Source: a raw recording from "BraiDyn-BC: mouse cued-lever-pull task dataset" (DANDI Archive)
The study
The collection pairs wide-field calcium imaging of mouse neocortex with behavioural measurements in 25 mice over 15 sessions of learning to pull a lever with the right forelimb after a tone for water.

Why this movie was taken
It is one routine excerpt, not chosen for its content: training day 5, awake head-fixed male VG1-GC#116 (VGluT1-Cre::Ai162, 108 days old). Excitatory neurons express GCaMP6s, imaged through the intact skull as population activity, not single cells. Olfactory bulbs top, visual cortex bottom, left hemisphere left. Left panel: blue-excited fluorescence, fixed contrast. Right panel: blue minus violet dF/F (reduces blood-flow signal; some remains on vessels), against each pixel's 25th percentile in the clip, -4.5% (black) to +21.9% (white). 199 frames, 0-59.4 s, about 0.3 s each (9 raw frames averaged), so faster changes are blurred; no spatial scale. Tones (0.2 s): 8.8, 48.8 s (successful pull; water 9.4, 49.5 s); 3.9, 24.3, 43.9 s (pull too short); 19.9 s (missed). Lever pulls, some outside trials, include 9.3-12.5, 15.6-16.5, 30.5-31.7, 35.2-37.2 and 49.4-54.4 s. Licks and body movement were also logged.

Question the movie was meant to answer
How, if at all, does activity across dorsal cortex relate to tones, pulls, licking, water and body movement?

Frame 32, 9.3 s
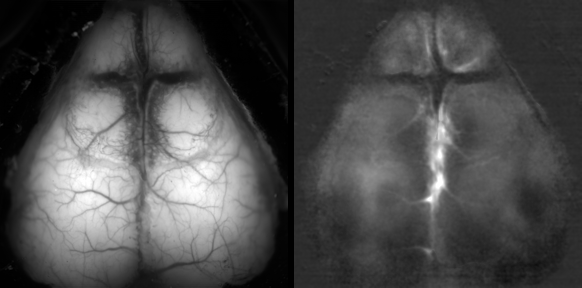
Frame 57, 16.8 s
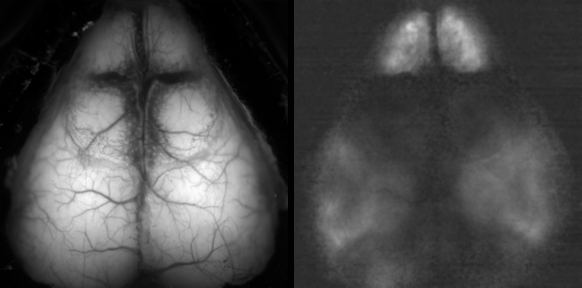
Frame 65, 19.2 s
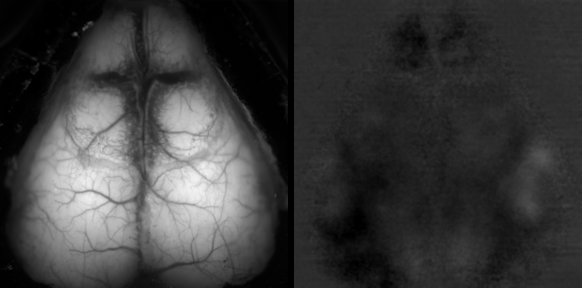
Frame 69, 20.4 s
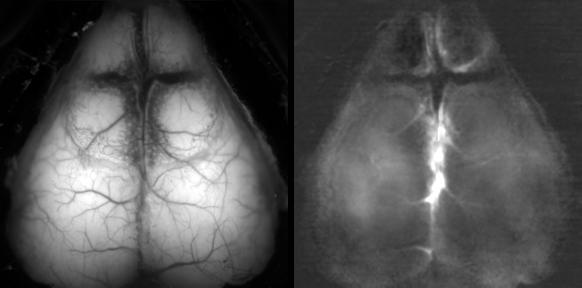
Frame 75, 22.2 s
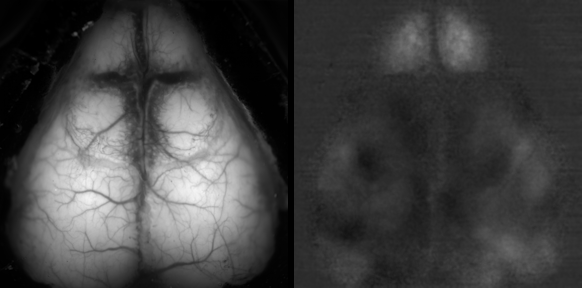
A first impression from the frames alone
Posterior cortex bursts without a logged tone, lick or pull, while limb/trunk cortex is silent. Seen: posterior populations reach about 13% (right, 6.6 s), 20% (right, 24.0 s) and 18% (left, 41.4 s), while limb/trunk cortex is dark or low. At 23.7 s the right posterior patch is already bright and at 42.3 s deep bilateral limb troughs follow. The stronger side switches and the sinus does not flare. The notes record a sub-tenth-pixel brain shift in each burst frame, opposite to the licking shift. The 17.4 s spacing may be chance; 58.8 s, the next interval, shows only modest posterior activity around it. Inference: an eye movement, a startle-like body adjustment, or an internally generated switch between visual and somatomotor networks. Saccade-related drive to mouse visual cortex is known, but the eyes were not examined here.

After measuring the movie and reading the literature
Brief visual-cortex flashes, cause not identified
In a mouse working in darkness, the visual cortex of both hemispheres lit up three times in a minute for roughly half a second, each time while no lick or lever pull was logged, but similar flashes in another session and a second mouse mostly fell close to licks or pulls, and their cause is untested.

The test that would explain these flashes, lining them up with eye position and face video, could not be run, so their cause is unknown. What is seen is real: three times in this minute the visual cortex of both hemispheres brightened within one 0.3 s frame and largely faded within about 0.6 s, though the second ran into licking. The stronger side reached 13.3, 20.5 and 17.0%. The blue channel carries the rise, the violet step is small, a tenth-pixel shift would change the region by only 0.24%, and no frames repeat.

The averaging, excerpt and projection cannot invent the flashes, but they limit them. Nine raw frames per picture hide the onset and true duration; one minute gives few events; the per-clip baseline sets how dark the limb area looks.

The first reader's framing holds only in part. No flash here overlaps a logged lick or pull, but the second comes just before a tone and licks. Across three movies, 3 of 12 flashes are clear of licks, pulls and tones, and 9 of 12 lie near a lick or pull against about 7.3 expected. Flashes neither avoid behaviour nor clearly follow it. Limb cortex was already low before each flash here and did not step down; in the second mouse it was not low at all. A switch between visual and body networks is not supported. Changing sides rests on two clearly one-sided events here, and 4 of 12 overall.

They repeat in 2 of 5 other clips: once in this mouse, eight times in a second mouse, and not in three clips, one of them of this same mouse. I claim nothing beyond these two mice.

The brain shift is largely a processing by-product. Frames were registered on the blue images, and simulation predicts -0.05 to -0.08 px from brightness alone, against -0.07 to -0.10 observed. A residue near 0.03 px remains in all four events of this mouse, so a small movement is not excluded.

A saccade is my leading guess, at about one in three. The nearest paper I opened, PMC9534749, shows saccades driving mouse V1 without retinal input, about three a minute under head fixation. Against it, rates here range from 0 to 8 a minute and no eye was examined. Small movements, spontaneous activity and light reaching the eye remain open; epileptiform events are unlikely. Passages read of the source paper do not report the flashes. What is new is only their description in these clips.

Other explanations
1. Small unlogged movement, whisk, startle, or the approach to or end of a pull, about 25%. For: 9 of 12 bursts near licks or pulls (about chance level); same-sign residual shift of about 0.03 px in 4 of 4 events of this mouse; small movements drive visual cortex. Against: no limb step at the bursts here. The load sensor cannot decide: 2-s bins read 0.8, 2.1 and 0.6, and the 2.1 bin (24-26 s) also holds licking and a pull.
2. Internally generated visual-network event, about 22%. For: ongoing activity is largely bilateral without movement, and less so in monocular V1. Against: isolated sharp onset; a switch with limb cortex is not supported.
3. Blink, stray light or excitation light reaching the eye, about 13%. Against: darkness and a light shield; not excluded.
4. Interictal-like GCaMP event, about 4%. Known ones are mostly antero-lateral and nearly always symmetric; the paper says none were seen. Sub-0.3 s shape is unresolved.
5. Motion, blood-flow or display artefact, about 1%.

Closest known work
Nearest, opened: PMC9534749 (Miura and Scanziani 2022). Same: mouse V1 driven by saccades without visual input, about 3 a minute head-fixed. Differs: single units with eye tracking, one area. Left as new here: only a description of a bilateral occipital wide-field burst in this dataset, with no link to saccades shown.
PMC10506534 (opened): saccade-responsive neurons across mouse visual areas; single cells, screen stimuli.
PMC6510533 (opened): bilateral ongoing wide-field activity with saccade and blink trials excluded, less bilateral in monocular V1; not isolated bursts.
PMC9905016 (opened): small movements explain sound-evoked V1 activity.
PMC5328594 (opened): spontaneous cortical motifs in awake mice; passages read show no such burst.
PMC5604087 (opened): epileptiform events in GCaMP6 lines; symmetric, antero-lateral.
PMC4458613 (search abstract only): visually evoked retrosplenial activity.

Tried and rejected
Limb-visual switch: no limb step here; in the second mouse limb sits at the 31st-72nd percentile and usually rises.
Shift as proof of movement: registration simulation explains roughly 70-83% of the step here, not all; also one equal step at 51.9 s has no burst. Level correlation with the prediction is 0.71-0.91 in six movies.
Mirror image: the 41.4 s map matches the mirrored 6.6 s map at r 0.85; no non-burst step reaches 0.85 unrounded but one rounds to it (95th percentile 0.48), so this is suggestive, not unique.
17.4 s spacing: p about 0.015, post hoc, three events. Bursts just before tones: 3 of 13 against 0.78 expected, p 0.04, post hoc; not claimed (that list included a last-frame event at 59.4 s).
A check crashed midway and was rerun as a check.
My first draft gave the 24.0 s load value as 0.4; the correct bin is 2.1.

